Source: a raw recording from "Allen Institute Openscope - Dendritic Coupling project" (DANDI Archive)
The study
Awake, head-fixed mice, free to run on a wheel, watch Gabor sequences and natural movies whose patterns are violated in later sessions. Two depths of visual cortex are imaged together to ask whether coupling between apical dendrites and somata depends on how well input matches prediction.

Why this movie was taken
It is one of many recordings, not chosen for its content, and may be uneventful. Male mouse 660986 (Rbp4-Cre;Camk2a-tTA;Ai93, 79 days), posteromedial visual area, sees movies in their habitual forward direction. GCaMP6f in layer 5 pyramidal neurons brightens as calcium rises. Left: nominal depth 12 µm, aimed at apical dendrites; right: 359 µm, aimed at cell bodies. Bright cells can ghost at the same spot in the other panel. Movies: 'worms' 0.7-9.7 s, 'flower' 10.7-19.7 and 20.7-29.8 s, 'Touch of Evil' 30.8-39.8 s, 'worms' from 40.8 s; blank screen between. Mean running speed reaches 7 cm/s at about 4-6 s and 4 cm/s at about 30-32 s. Clip 0-42.55 s, 160 frames, about 0.27 s apart, each averaging 3 raw frames (11.2 Hz). Motion-corrected and denoised; fixed contrast set separately per panel; downsized; scale not recorded.

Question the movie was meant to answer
How does calcium signal vary at each depth during familiar movies, blanks and running, and are the two planes related?

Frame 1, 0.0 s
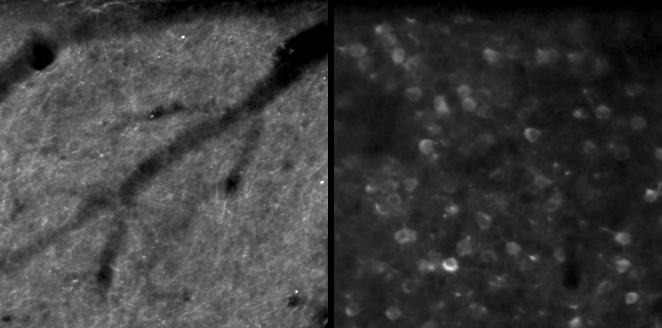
Layer 5 pyramidal neurons of visual cortex span the cortical depth: each soma sends an apical dendrite upward that branches into a tuft in layer 1. In other work, basal dendrites near the soma receive much of the feedforward drive, while tufts collect long-range feedback; somatic spikes can travel up the trunk, and strong tuft input can trigger dendritic calcium spikes. Sampling both depths during familiar movies gives a baseline for asking how tightly these compartments follow each other before predictions are violated.

GCaMP6f reports calcium in both places. In the superficial plane, fine labelled processes form a dense felt, probably mostly tuft branches, interrupted by unlabelled pial and penetrating vessels. In the deep plane, scattered somata appear as rings because the indicator is largely kept out of the nucleus, and a few show a short length of proximal dendrite.

Just before the first movie, with the screen blank, most somata are dim and a few are brighter. Those few may be firing or may simply express more indicator; a single frame cannot separate these. The tuft felt is fairly even, with no obvious branch standing out, but its brightness cannot be compared with the somata because contrast was set separately.

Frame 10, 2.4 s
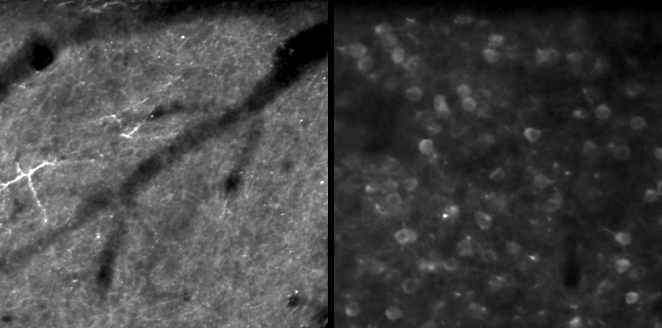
One tuft, or a large part of one, has a strong calcium event about 1.7 s into 'worms'. Branches meeting at a common node are faint at 2.1 s and brilliant by 2.4 s, while a second group near a small vessel brightens almost together with them. Such joint recruitment suggests a regenerative signal, probably a dendritic calcium spike, back-propagating somatic spikes or both. The two groups may belong to one neuron or two. Earlier, a short process beside a penetrating vessel brightened at 0.5-0.8 s and faded, either a local event or the only part of a larger one in the plane.

Among the somata, the brightest at the start dims by about 0.5 s, before the movie begins, so it had been active rather than just strongly labelled. Most others change little. A compact spot, probably an apical trunk in cross-section, brightens alongside the tuft, but coincidence alone cannot link them. One event likewise cannot be assigned to the movie.

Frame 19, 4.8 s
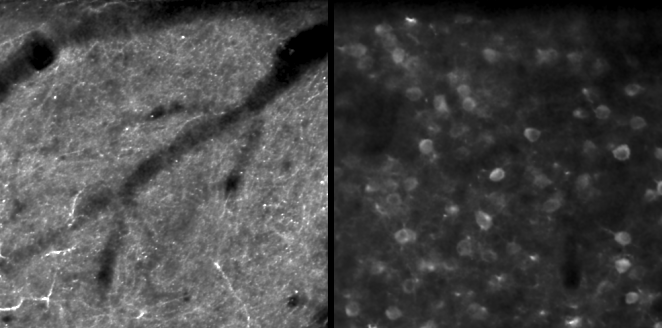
Activity passes through different small sets of neurons rather than rising across the population. The first tuft stays bright through 2.7 s and is back to baseline by 3.2 s, whole branches fading together. A second arbor near the deep end of a penetrating vessel begins at 3.7 s, peaks at 4.0 s and is gone by 4.8 s, when several other branches have lit up. Each again involves long, connected stretches, favouring regenerative events over isolated synaptic input.

The somata also take turns. One brightens from 2.9 s, peaks at 3.5 s and fades over more than a second, perhaps from continued firing or slower calcium clearance in its larger volume. Only a few thin branches above the main vessel light as it peaks, so most of its tuft may lie outside the field. Another peaks with the second arbor at 4.0 s, and a third rises at 4.3 s to a peak at 4.5 s. The putative trunk fades with the first tuft, strengthening that link without proving it. The first events precede the running bout that begins at about 4.3 s, so running is not required for them, although later recruitment overlaps it.

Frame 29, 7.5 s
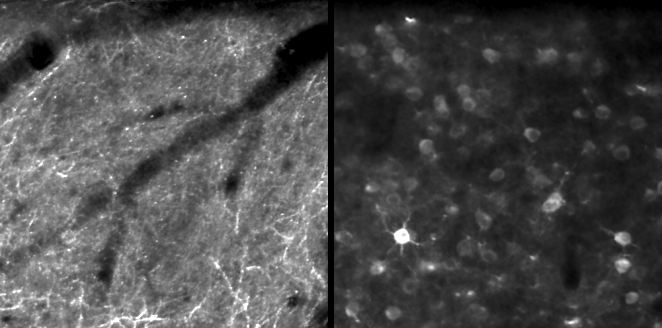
Tuft and somatic activity now arrives in brief waves during a running bout, the last broader than those before, so the earlier picture of only small sets taking turns needs widening. Long branches light at 5.1 s along the right margin, across the main vessel and near the upper-left vessel, hold through 5.4 s and have mostly faded by 5.6 s. A soma at the right edge brightens with the right-margin branches from 5.1 s, a tentative pair; a neighbour rises a frame later and takes about another second to fade. At 6.2 s a left-margin arbor flashes with two compact deep cells, one extending bright proximal dendrites; the branches are dark by 6.7 s but the cells linger. Thin dendrites probably clear calcium faster, though continued somatic firing could also explain the lag.

After a quiet moment at 7.0 s, branches along the lower edge return at 7.2 s and branches in several regions join by 7.5 s. One dim soma becomes brilliant and its radiating proximal dendrites fill with signal, suggesting a spike burst back-propagating into them; another soma brightens more modestly. The planes are coactive, but most branches cannot be traced to a soma, and rounded superficial spots matching bright deep cells are probably ghosts. Mean running is still about 6 cm/s and 'worms' continues, so this wave may reflect locomotion, the movie or spontaneous drive.

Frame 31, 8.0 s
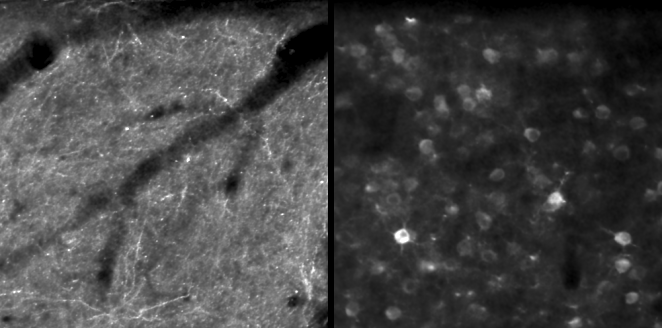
The broad wave ends quickly and different tufts take over. Most branches lit at 7.5 s are much dimmer by 7.8 s, while a long branch arcs across the main vessel and down toward the right margin. By 8.0 s the fan beside the lower penetrating vessel is brightening again: its branches lie where the arbor fired at 4.0 s, so one tuft is probably being recruited a second time. Others light along the bottom edge. These connected stretches suggest regenerative events, probably in several neurons.

The brilliant soma outlasts the tuft wave. Its proximal dendrites dim by 8.0 s and its darker nucleus reappears as cytoplasmic signal falls, consistent with faster clearance in thin processes after a burst. The rounded superficial spot at the same place dims with it, supporting the ghost interpretation. Meanwhile, a dim soma high in the deep plane brightens by 8.0 s, and signal strengthens on one side of an already active cell, perhaps an overlapping neighbour. Tuft and somatic recruitment coincide again, but no branch can be matched to its soma. 'Worms' continues, so this turnover needs no movie onset or offset; the mouse is still running.

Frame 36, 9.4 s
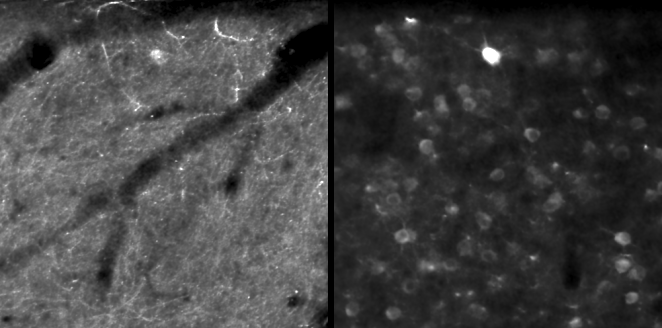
Two neuronal events follow each other, the first a repeat and the second a partial match between tuft and soma. The fan beside the lower penetrating vessel is brilliant by 8.3 s, its branches converging on a shared node. They are the same branches that fired at 4.0 s, which supports one large tuft firing regeneratively twice. The soma that peaked with it at 4.0 s stays dim, so that coincidence probably did not identify its source. The fan weakens by 8.8 s and is nearly gone by 9.1 s. Several deep cells brighten over 8.3-8.6 s, but their link to it is unknown.

By 8.6 s, one upper soma becomes brilliant as its proximal dendrites fill, probably during a spike burst. Superficial branches around the same lateral position light in that frame, peak at 8.8-9.1 s and weaken by 9.4 s, while the soma stays saturated. The lit set also reaches far down and across the field, and a compact profile near the right edge rises and falls with it, so several neurons probably took part. In other recordings of this mouse, a branch beside this soma lights with it while the more distant ones do not, supporting a match for part of the set. The rounded superficial spot above the soma is probably ghosting. This sampling cannot show which compartment led. All this precedes the end of 'worms'.

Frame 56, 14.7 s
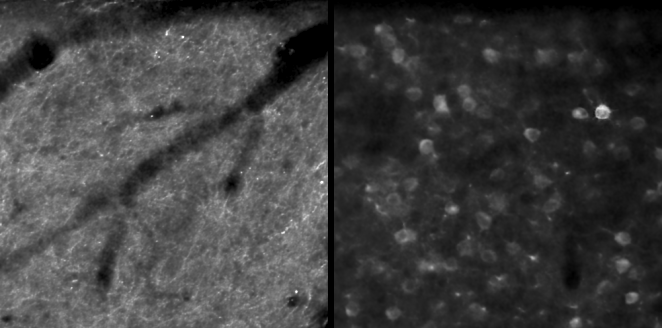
Layer 5 settles into a quiet spell as running stops and the movie changes, then single neurons fire again. The bursting upper soma sheds its calcium over about three seconds, approaching the level of its neighbours by 12.8 s, whereas the branches that lit with it are nearly dark by 9.6-9.9 s. This fits slower clearance of a large somatic load, possibly with some continued firing, so the different decays do not argue against one neuron.

During the blank, from 9.9 to 10.4 s, long branches beside the main vessel, at the left margin and near the lower penetrating vessel light up, along with one blurred deep cell; all have faded by 11.2 s. Tuft events therefore do not require a movie on screen.

'Flower' begins at 10.7 s, but neither plane shows a broad onset response at 11.2-12.8 s. One soma then ignites at 13.1 s with its proximal dendrites filled, peaks at 13.4 s and has lost over half its signal by 13.9 s, with no arbor in layer 1. Another brightens from 14.4 s and peaks at 14.7 s as its neighbour starts to rise. Only small superficial spots and a few short branch segments accompany this second cell, so no tuft match is evident.

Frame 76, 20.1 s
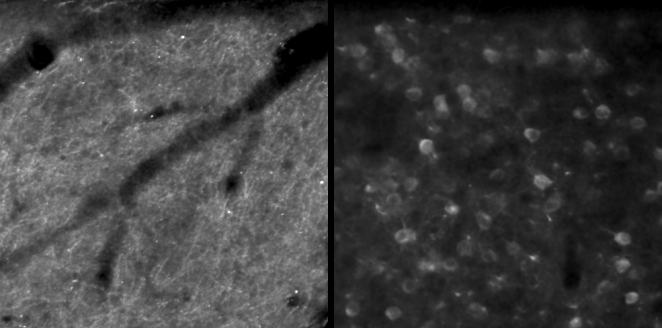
Single layer 5 neurons keep firing in turn through the rest of 'flower', while the tufts stay comparatively quiet. The soma that peaked at 14.7 s falls to baseline by 15.5 s, while its neighbour becomes brilliant at 15.0 s and holds for half a second, so these adjacent cells follow separate schedules. A small deep soma brightens from 15.8 s, stays near saturation at 16.3-17.7 s with a second rise at 17.1 s, and falls close to baseline by 19.3 s, probably after repeated spike bursts. The spot above it lies at a dark vessel junction and follows the soma's time course, so it is best read as ghosting.

No large arbor accompanies this long activity. Back-propagating spikes may weaken before reaching layer 1, as they often do in V1 layer 5 [PMC6974354], or the tuft may lie outside the field.

A soma near the right edge fires at 19.0 s and is back near baseline by 19.8 s. A more central one rises at 19.3 s, peaks at 19.8 s, as 'flower' ends, and is already fading at 20.1 s. A superficial branch cluster near the small upper vessel lights briefly at 19.8 s, with no traceable link to that soma. Because the soma's rise began before the offset, a response to the blank is unsupported.

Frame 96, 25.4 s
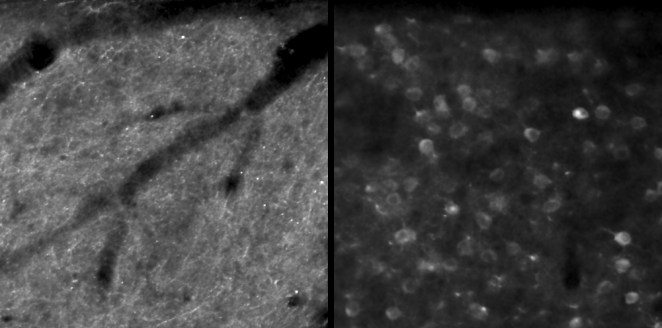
Layer 5 is at its quietest across the blank and the start of the second 'flower', with no broad onset response. The central soma from the previous interval is at baseline by 20.6 s, and almost no deep cell rises until about 22.2 s. At 22.7 s one long branch at the left margin becomes brilliant, with a short process beside the deep end of a penetrating vessel; both are dark by 23.3 s, and no soma brightens strongly with them. The short process is the one that fired alone at 0.5-0.8 s, so it can be active without the left-margin branch, suggesting separate local events or different neurons. The long branch could be a local dendritic spike, or the only in-plane part of a tuft whose soma lies outside the field.

By 24.3-24.9 s two well-separated somata fire strongly, one filling its proximal dendrites, yet no arbor lights in layer 1; the rounded superficial spots above them are probably ghosts. The lower cell has lost about four-fifths of its signal by 25.4 s while the other, which started a frame later, remains brighter. Such a fast fall shows that a soma can lose most of its signal within about a second, so continued firing, rather than volume alone, probably explains some of the slow somatic decays seen earlier.

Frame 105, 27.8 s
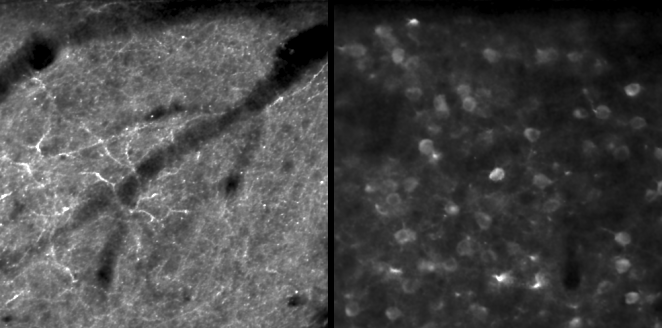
Layer 5 leaves its sparse regime as two tuft waves follow each other within late 'flower', the second the most extensive for many seconds. Thin branches along the lower edge rise first, at 26.2-26.5 s. By 26.8 s an upper soma near the right edge saturates while branches light on both sides of the main vessel. Those branches strengthen at 27.0 s and fade by 27.3-27.6 s, ahead of the soma. Part of this set also fired at 8.8-9.1 s, when that soma was silent, and the same compact profile near the right edge rose with it both times. The profile is thus the better match for these branches, perhaps as the trunk of a deeper neuron. A second compact profile, beside a soma, also flashes at 27.0-27.6 s.

Within a single frame at 27.8 s, thick, forking branches around the vessel fork light almost together. Their spread from several nodes suggests regenerative events in one large tuft or, more likely, several neurons. A central soma and three compact profiles low in the deep plane, perhaps trunks or partly sectioned somata, brighten in the same step, so both depths are recruited together, order unresolved. The movie is mid-course, so its onset does not explain this; the mouse has begun to move again (mean about 2 cm/s from 25.5 s), so locomotion or arousal may contribute.

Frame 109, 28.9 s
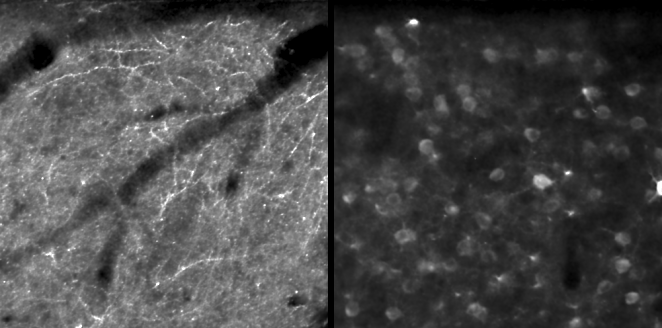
The vessel-fork wave dies out and fresh neurons take over, so layer 5 stays in its busy regime through rapid handoffs. The fork branches peak at 28.1 s and are mostly dim by 28.4 s, when a branch near the upper vessel and long ones along the right margin are lit. By 28.9 s a fan of thin branches fills the region above the main vessel and another cluster lights below it, probably regenerative events in several tufts.

Two somata ignite at 28.1 s. The central one fills its proximal dendrites and peaks at 28.4 s; the right-edge one stays saturated, its dendrites radiating, consistent with sustained bursting. This same right-edge soma fired with some of the same right-margin branches at 5.1-5.4 s, so their pairing now rests on two joint events, although a neighbouring neuron could share them.

The compact deep profiles peak with the fork tufts at 28.1 s and fade after them, and several others brighten at 28.9 s with the new tufts. This repeated pairing strengthens the trunk interpretation, perhaps of neurons with deeper somata, but no connection is traced.

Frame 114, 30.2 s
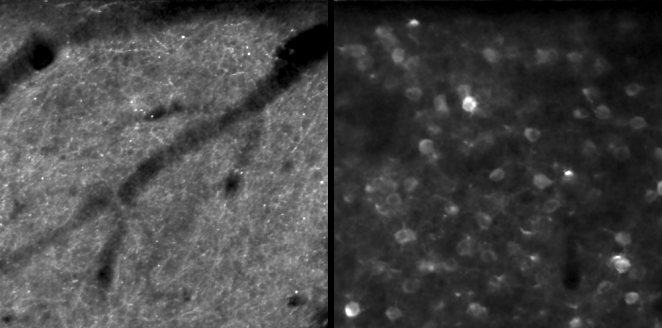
Layer 5 ends its long run of tuft waves with one more strong event, then tuft activity falls away while somata keep igniting. Above the main vessel, the thin branches blaze by 29.2 s as the cluster below it fades. They stay bright through 29.7 s, with a process apparently continuing across the vessel and other stretches lit along the right margin, which suggests a large regenerative event, perhaps in more than one neuron. An upper soma lying roughly beneath that crossing peaks at 29.2 s and fades with the branches, a third tentative tuft-soma pair.

By 30.2 s the tufts are nearly dark. 'Flower' ended at 29.8 s, but branches rise and fall this fast mid-movie too, so an offset effect is unproven. Somatic handoff continues: a cell along the lower edge fires at 29.2-29.4 s, a lower-left cell with a thin ascending process at 29.7 s, and a central upper cell at 30.0 s. The last saturates without a matching arbor, so depths dissociate again. One compact deep profile outlasts the tufts, which weakens a simple trunk reading for it.

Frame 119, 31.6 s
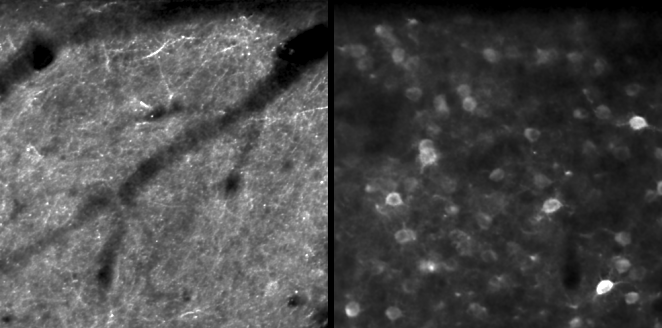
Layer 5 goes quiet across the blank and the start of 'Touch of Evil' at 30.8 s, then a joint wave recruits both depths. The saturated central upper soma falls to a moderate level by 30.8 s, and the lower-edge and lower-left cells dim too, so bursting has probably stopped. The compact deep profile fades only gradually.

A lower-right soma rises slightly at 31.0 s and saturates at 31.3 s, when branches above the main vessel are only starting to brighten. By 31.6 s those branches, others beside the small upper vessel and a long one at the right margin are brilliant, while at least four more somata ignite, some filling proximal dendrites. The right-margin branch passes near the position of one of these cells, another tentative pair. The soft round patch above the lower-right soma is probably ghosting.

The wave comes 0.5-0.8 s after movie onset, unlike the 'flower' onsets, but running is also near its second peak, so a visual response, locomotion or spontaneous activity could explain it.

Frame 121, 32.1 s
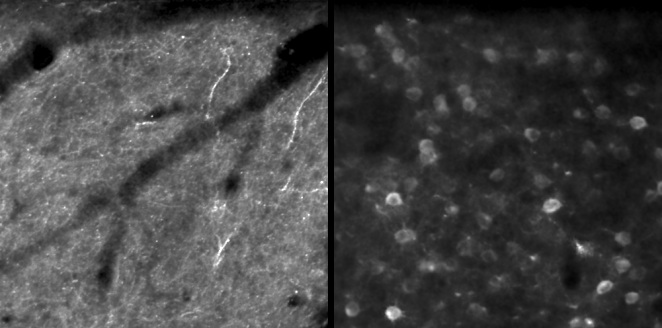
The joint wave passes to a different set of neurons within about half a second. The branches above the main vessel and beside the small upper vessel weaken at 31.8 s. A compact deep profile that flashed with them weakens too, but it lies at or beside the cell body that fired with the left-margin arbor at 6.2 s, so it is poor evidence for a trunk; that arbor is dark now. By 31.8 s other branches are rising. At 32.1 s, a curved process above the main vessel, a forked one well below it and a long one descending the right margin are brilliant. The first two are roughly aligned and may be parts of one tuft dipping in and out of the plane.

The first somata peak in turn. The lower-right cell begins to dim at 31.8 s, as two others reach their maximum, and the upper-right cell has fallen sharply by 32.1 s, after its candidate branch weakened. A lower-left soma also ignites. A ragged spray beside the deep vessel rises with the new branches, probably the edge of a soma and its dendrites just outside the plane. It lies near the forked branch laterally, a tentative pair. This turnover argues against one uniform response to movie onset or running.

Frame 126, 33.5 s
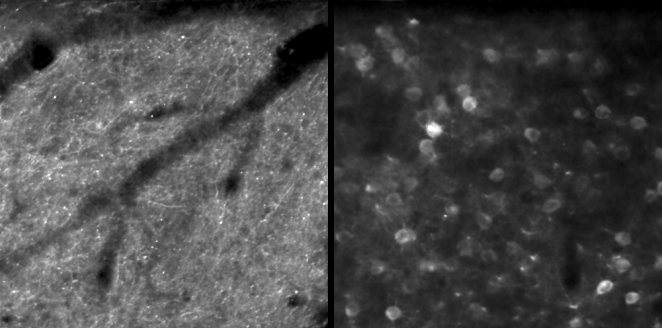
Layer 5 drops out of the joint wave almost at once, then restarts first at its cell bodies. By 32.4 s the right-margin branch is nearly dark and the curved and forked processes are faint, while the lower-left and central-right somata have also dimmed sharply. Such rapid, shared loss suggests spiking and dendritic events stopped together. The ragged spray beside the deep vessel fades in step with the forked branch by 32.6 s, modestly strengthening that tentative pair. 'Touch of Evil' continues and running still averages about 3 cm/s, so neither the movie's presence nor continued locomotion alone sustains the wave.

After a lull at 32.6-32.9 s, an upper soma starts to brighten at 33.2 s and saturates by 33.5 s, probably bursting, as a neighbour rises more modestly. The lower-right soma also reactivates, from 33.2 s. Layer 1 shows only a faint, diffuse rise in fine branches by 33.5 s, with no bright arbor. Somatic activity is thus more conspicuous than tuft activity at this moment; weakly back-propagating spikes, out-of-field tufts or a short delay between different neurons could explain this.

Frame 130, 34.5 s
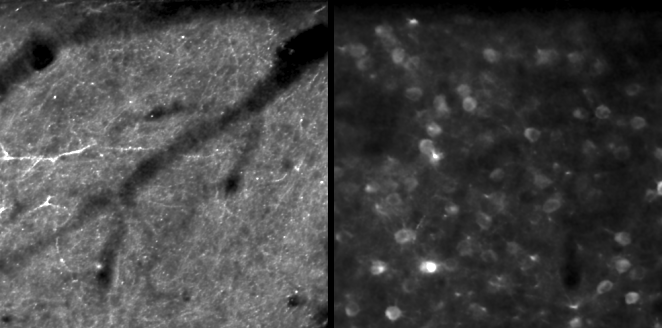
Layer 5 restarts at both depths, so the mainly somatic phase was short. At 33.7 s branches light above the main vessel, below its fork and around the deep end of a penetrating vessel, while a lower-left soma, a right-edge soma, a small central profile and a bright spray at the lower end of the deep vessel all brighten. This spray is separate from the one seen at the vessel's other end at 32.1 s. The widely separated branches suggest regenerative events in several neurons. The earlier upper soma is already at its peak and then dims, so it is an unlikely common source.

By 34.0 s a long branch toward the right margin joins in, fading by 34.5 s. The right-edge soma peaks then, and some right-margin branches now light with it for a third time after 5.1-5.4 and 28.4-28.6 s, which makes this one of the better-supported pairings.

A second handoff follows. A compact profile beside a soma ignites at 34.2 s, then a thick, forking left-margin arbor blazes at 34.5 s as another lower-left soma saturates. This arbor is the one that fired at 6.2 s, and the same soma fired with it then. The compact profile did not, and it flashed at 27.0-27.6 s without the arbor, so the soma is the likelier source. The superficial spot at the vessel above that soma is probably ghosting. Running averages about 0 from 34 s.

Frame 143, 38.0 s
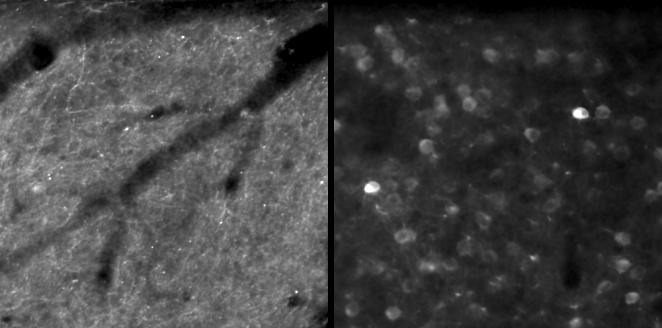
Layer 5 ends this run of waves with one broad tuft event, then returns to somata igniting one or two at a time. At 34.8-35.1 s long branches light above the main vessel as the left-margin arbor begins to weaken, with shorter ones following along the lower edge, probably regenerative events in several neurons. A compact deep profile near the centre peaks with them at 35.1 s. It also brightened at 33.7-34.0 s with overlapping branches, so a trunk reading is plausible. Nearly all these branches are dark by 35.6 s, whereas the lower-left soma falls through 36.4 s; after the 6.2 s event it likewise outlasted the arbor, so the lag does not weaken their pairing.

At 35.6 s an upper-right soma saturates and its proximal dendrites fill, probably during a burst; a few branches roughly above it are lit, a tentative pair. The lower-right soma fires again at 35.8 s. An upper-left soma follows at 36.6-36.9 s, then a left soma, rising from 37.5 s, and the upper-right cell's immediate neighbour at 38.0 s. Only a short fork and thin, faint branches accompany these later events; soft superficial patches above the cells are probably ghosts. 'Touch of Evil' plays throughout while the mouse is no longer running, so the continuing movie does not by itself sustain tuft activity.

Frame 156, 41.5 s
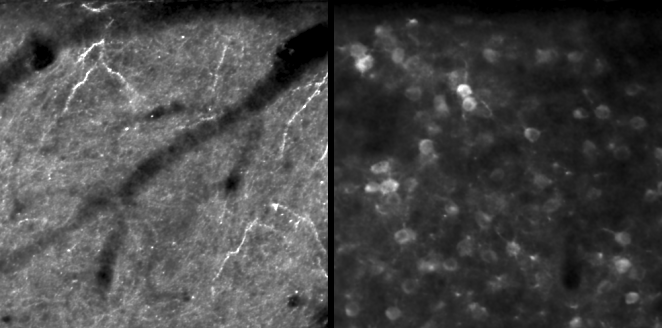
Layer 5 stays mostly sparse through the end of 'Touch of Evil', then a wave recruits both depths after 'worms' begins. At 38.3-38.5 s a thin, bent branch lights near the upper-left vessel as the left soma peaks, but it is dark by 39.1 s. That soma fades over the next two seconds, and the superficial spot above it fades too, as a ghost would. A small lower soma fires at 39.6 s, the cell that was bright at the very start. In the blank, at 40.1 s, branches near the main vessel light together with the compact profile near the right edge. They overlap those at 8.8-9.1 and 27.0 s, and the profile joined them every time while the brightest soma differed or was absent. A compact upper-left profile flashes too, peaking at 40.4 s.

One of two adjacent central upper somata is already bright at 40.7 s, in the frame spanning movie onset, while layer 1 is quiet, so its rise is probably too early to be a visual response. By 41.5 s its neighbour is brighter, an upper-left soma and two left somata have risen, and branches blaze in several regions, probably regenerative events in several tufts. One limb of an upper fork ends roughly above the central pair, a tentative match.

This wave starts about 0.4-0.7 s after movie onset, resembling 'Touch of Evil', but without running. An onset response is possible, but the early soma, the quiet 'flower' onsets and frequent mid-movie waves keep spontaneous activity plausible.

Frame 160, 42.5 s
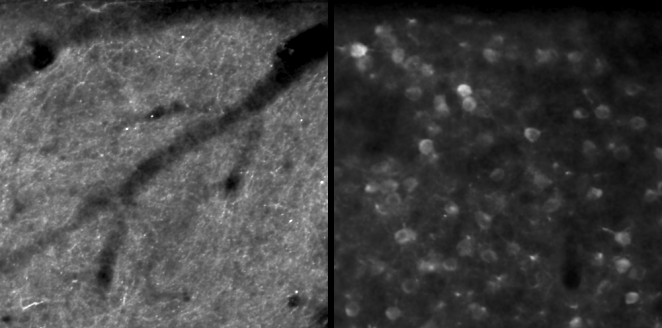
The wave hands off to a second set of neurons, then layer 1 falls nearly silent while 'worms' continues. By 41.7 s the lower-right branches have almost gone dark, but the upper fork stays bright as the upper cell of the central pair saturates and its proximal dendrites fill. The fork fades over 42.0-42.3 s, before the soma, keeping their pairing plausible.

At 42.0 s branches beside a penetrating vessel and toward the right margin light together with a right-hand soma and a compact profile below it; all weaken by 42.3 s. Some branches lie roughly above that soma, another tentative pair. An upper-left soma also ignites, its dendrites radiating as in a burst, without a clear matching arbor, while its formerly brighter neighbour and the left somata fade.

By 42.5 s only a short lower-left branch stands out, though the upper-left and central somata remain elevated. The depths are thus often recruited in the same brief waves, but not one-for-one, and this recording cannot separate movie, running and spontaneous causes.

